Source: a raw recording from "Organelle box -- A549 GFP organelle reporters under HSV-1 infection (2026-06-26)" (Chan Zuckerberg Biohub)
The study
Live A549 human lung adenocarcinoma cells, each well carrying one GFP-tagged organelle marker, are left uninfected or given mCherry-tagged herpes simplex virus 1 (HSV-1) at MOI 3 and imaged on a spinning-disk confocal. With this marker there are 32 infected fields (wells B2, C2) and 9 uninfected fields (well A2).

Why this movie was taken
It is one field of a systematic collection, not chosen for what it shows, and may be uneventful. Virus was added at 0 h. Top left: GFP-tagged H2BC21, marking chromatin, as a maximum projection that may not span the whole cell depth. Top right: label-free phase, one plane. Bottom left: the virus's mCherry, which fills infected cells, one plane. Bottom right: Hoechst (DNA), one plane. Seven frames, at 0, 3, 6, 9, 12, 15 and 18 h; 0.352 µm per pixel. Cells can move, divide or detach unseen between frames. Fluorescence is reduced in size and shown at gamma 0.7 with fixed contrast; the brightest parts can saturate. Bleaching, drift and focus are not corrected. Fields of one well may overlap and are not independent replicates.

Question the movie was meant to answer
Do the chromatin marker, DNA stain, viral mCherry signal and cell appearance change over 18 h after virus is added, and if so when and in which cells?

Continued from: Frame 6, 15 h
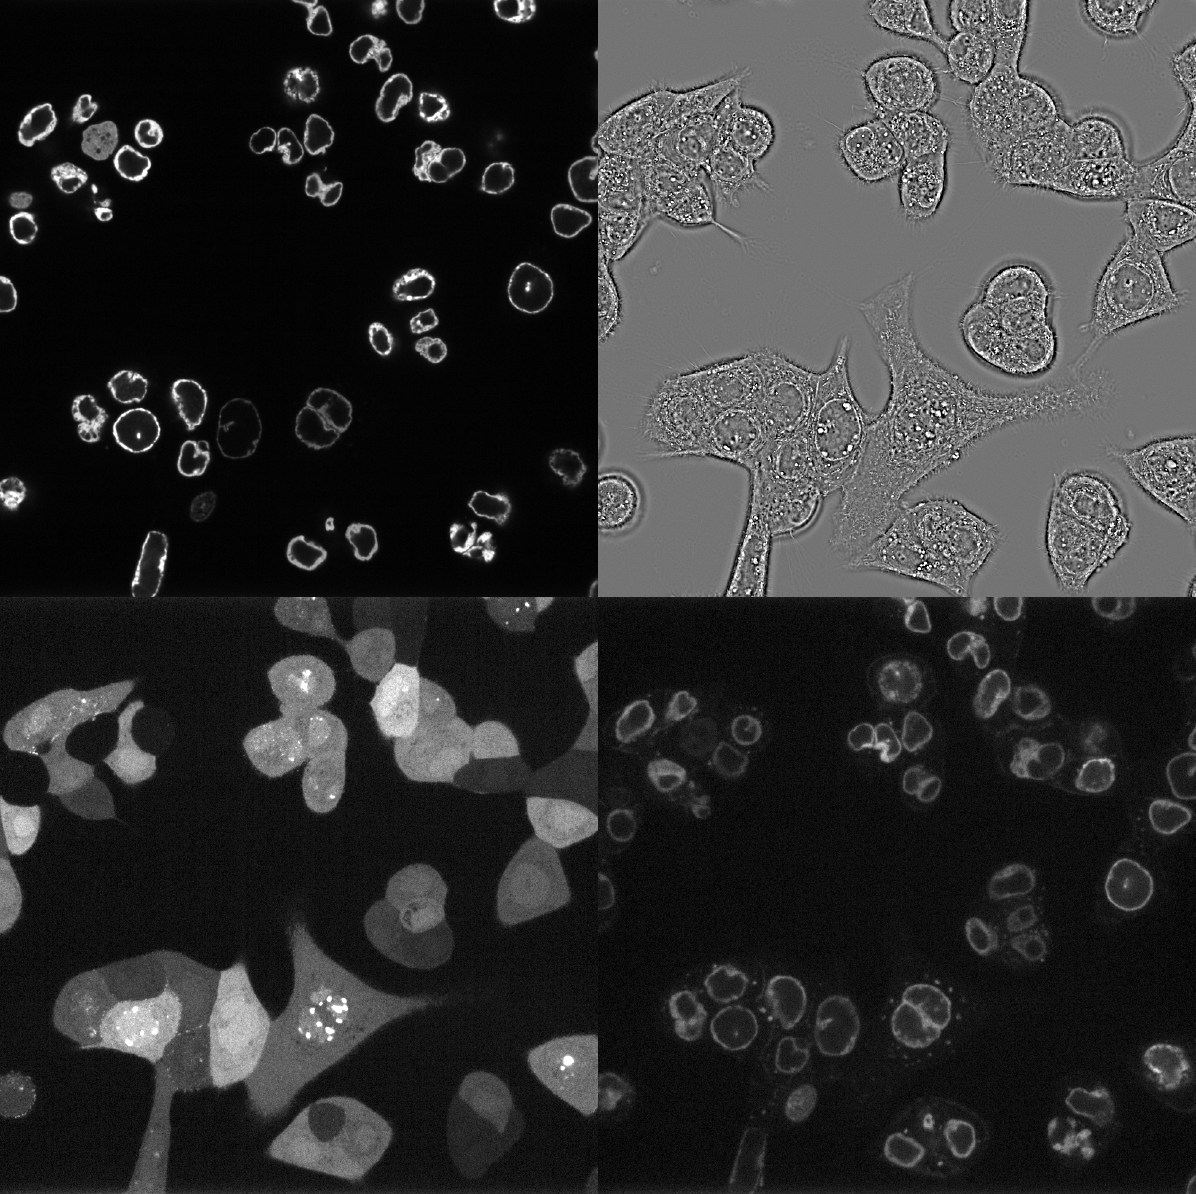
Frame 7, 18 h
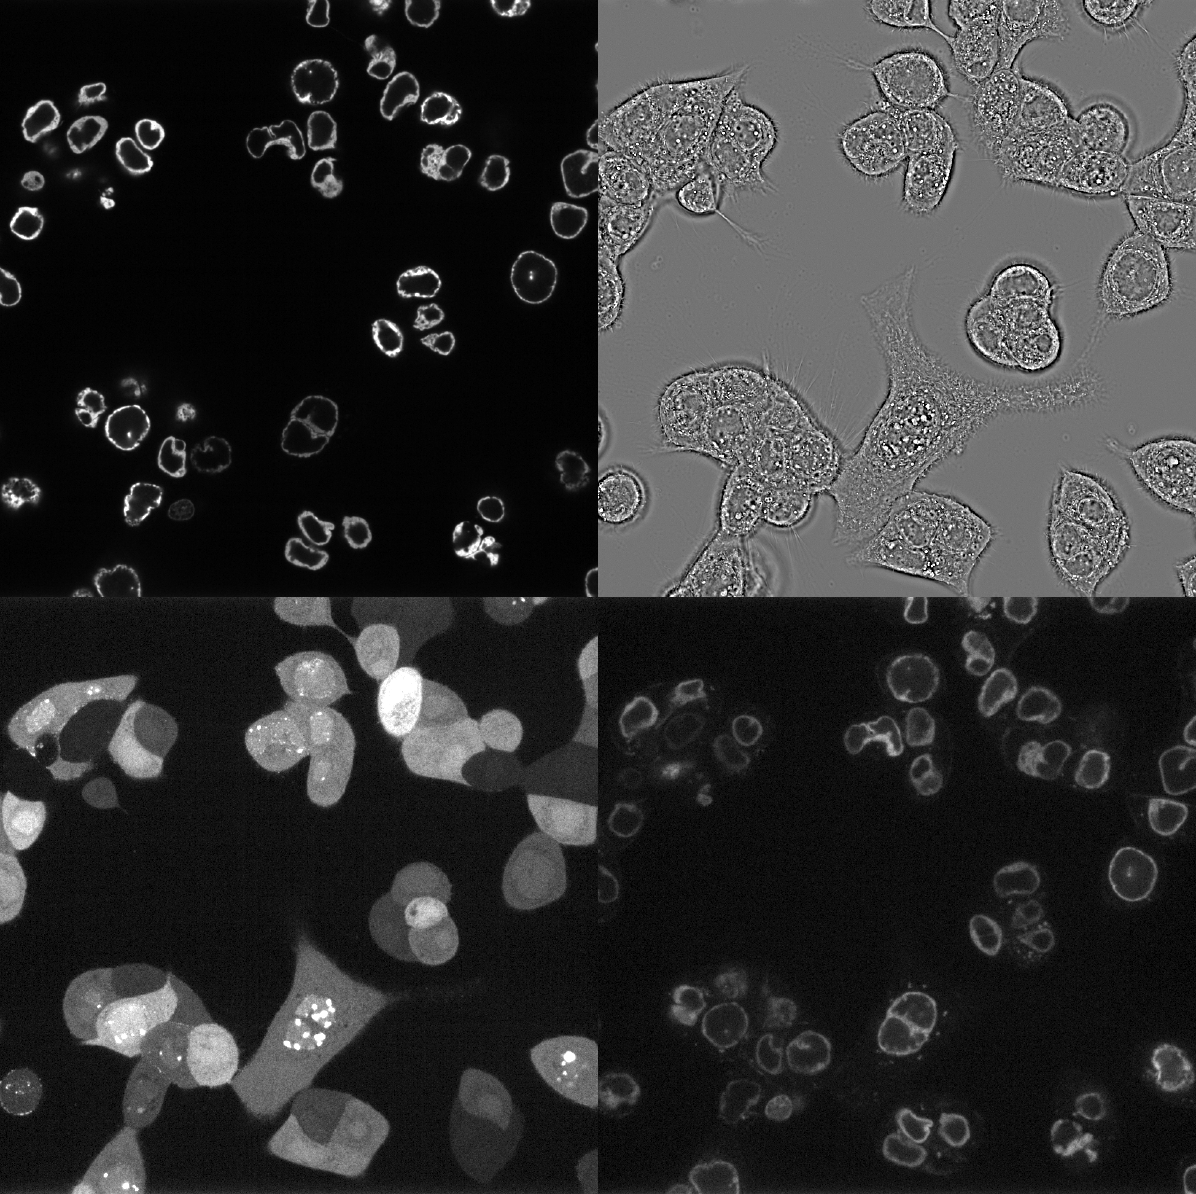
The infection has now cleared one more late nucleus, but it has not reached every cell. In the upper-left group, the mottled nucleus has opened into an H2B-GFP rim while its cell shows only weak, newly measurable mCherry. Its neighbour already had a ring nucleus at 15 h, when mCherry was barely above background, and only now shows clear mCherry. In these cells chromatin displacement precedes strong reporter signal, probably because viral replication starts before much mCherry accumulates.

Two cells remain essentially mCherry-negative with filled nuclei: one at the edge of the upper-left group and one, small and strongly Hoechst-stained, at the lower edge of the lower-left cluster. They may have escaped productive infection or be very late, and they link the absence of reporter to intact chromatin in the same field.

Older infections continue to strengthen and contract. mCherry has surged in the upper-chain cell, now a bright oval, while the bright cell beside the binucleate one has rounded and its dim nucleus has become smaller. Its cluster has compacted, probably lifting some blurred nuclei out of focus. The binucleate cell stays spread, and its nuclear foci now cover more than four times their area at 9 h. Retained mCherry argues against widespread lysis.

The upper cell that rounded by 15 h now has a smoother chromatin rim, dispersed foci and pointed margins, so its nucleus has not collapsed.

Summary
HSV-1 replicates in the nucleus, where expanding viral compartments probably displace histone-bound host DNA, as shown with H2B in other cells (PMC6832731). H2B-GFP follows that chromatin, Hoechst stains DNA, and mCherry reports viral gene expression.

At 0 h, the A549 cells were mostly spread, with filled interphase nuclei and no mCherry. By 3 h many had drawn in their edges, and chromatin looked finely holed, partly from sharper focus; mCherry was at the edge of detection in about three cells. By 6 h roughly a dozen cells contained clear mCherry, and about a third of measured nuclei were hollow. From 9 h the infection spread through much of the population: voids merged in lagging nuclei, including the binucleate pair, and mCherry gathered into foci. The slowest cells, mainly in the upper-left group, opened their nuclei between 12 and 18 h, through delayed infection or spread from neighbours.

By 18 h most nuclei were rims or irregular shells, one had fragmented, and two mCherry-negative cells still had filled nuclei. Many cells had rounded and clustered, but the binucleate cell stayed spread. Most retained mCherry, so widespread lysis is unlikely.

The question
The movie clearly shows all four readouts changing. Cell shape changes first (3 h); clear mCherry and pronounced chromatin clearing appear in a subset at 6 h, spread at 9 h, and reach late cells at 15–18 h. Hoechst follows H2B-GFP to the rim without visibly refilling the interior, so host DNA displacement dominates its pattern.

Comparison with two uninfected fields supports infection as the cause. There cells spread and kept dividing for 18 h, nuclei stayed filled and mCherry stayed absent, so imaging and Hoechst alone do not explain the retraction or the rims. Here coverage fell from about 88% to 59%; an infected field of the other well also retracted and formed rims, a few already at 3 h. What triggers the 3 h retraction is less certain, since it precedes clear reporter and an effect of the inoculum cannot be separated. Three-hour intervals leave onset times coarse, GFP may not span the whole cell depth and the other channels are single planes, so some nuclear changes reflect focus.

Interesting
1. Chromatin clearing can precede strong mCherry. In the upper-left group, one nucleus was a ring at 15 h with mCherry barely above background and clear signal only at 18 h; the mottled nucleus opened by 18 h with weak mCherry. Replication may outpace reporter accumulation, or these genomes may express mCherry poorly. I am moderately confident; imaging every 15 minutes, then staining ICP8 in the same cells, would test it.

2. The binucleate cell's two nuclei shrank by about 30% by 6 h, then regained their original size as they cleared together. mCherry foci over them grew from tiny dots at 6 h to about 14 µm² in total at 9 h and 59 µm² at 18 h. A shared cytoplasm may synchronise the nuclei, while the foci could be viral assemblies or reporter aggregates. The growth is clear, though the foci saturate; their identity is not. Z-stacks, photobleaching recovery and capsid or ICP8 staining could separate these, and more binucleate cells would test synchrony.

3. The cell apparently in prometaphase at 6 h gave way to two unequal H2B-GFP and Hoechst masses at 9 h, in a weakly mCherry-positive cell body. Both developed cavities from 12 h, and by 18 h one was a thick, broken shell and the other stayed angular and clumped. Infection may have disrupted mitotic exit or nuclear reassembly and then cleared the misshapen nuclei, whereas uninfected cells were seen in normal-looking anaphase. Confidence is low; frequent imaging with lamin and caspase reporters, against uninfected mitoses, would help.

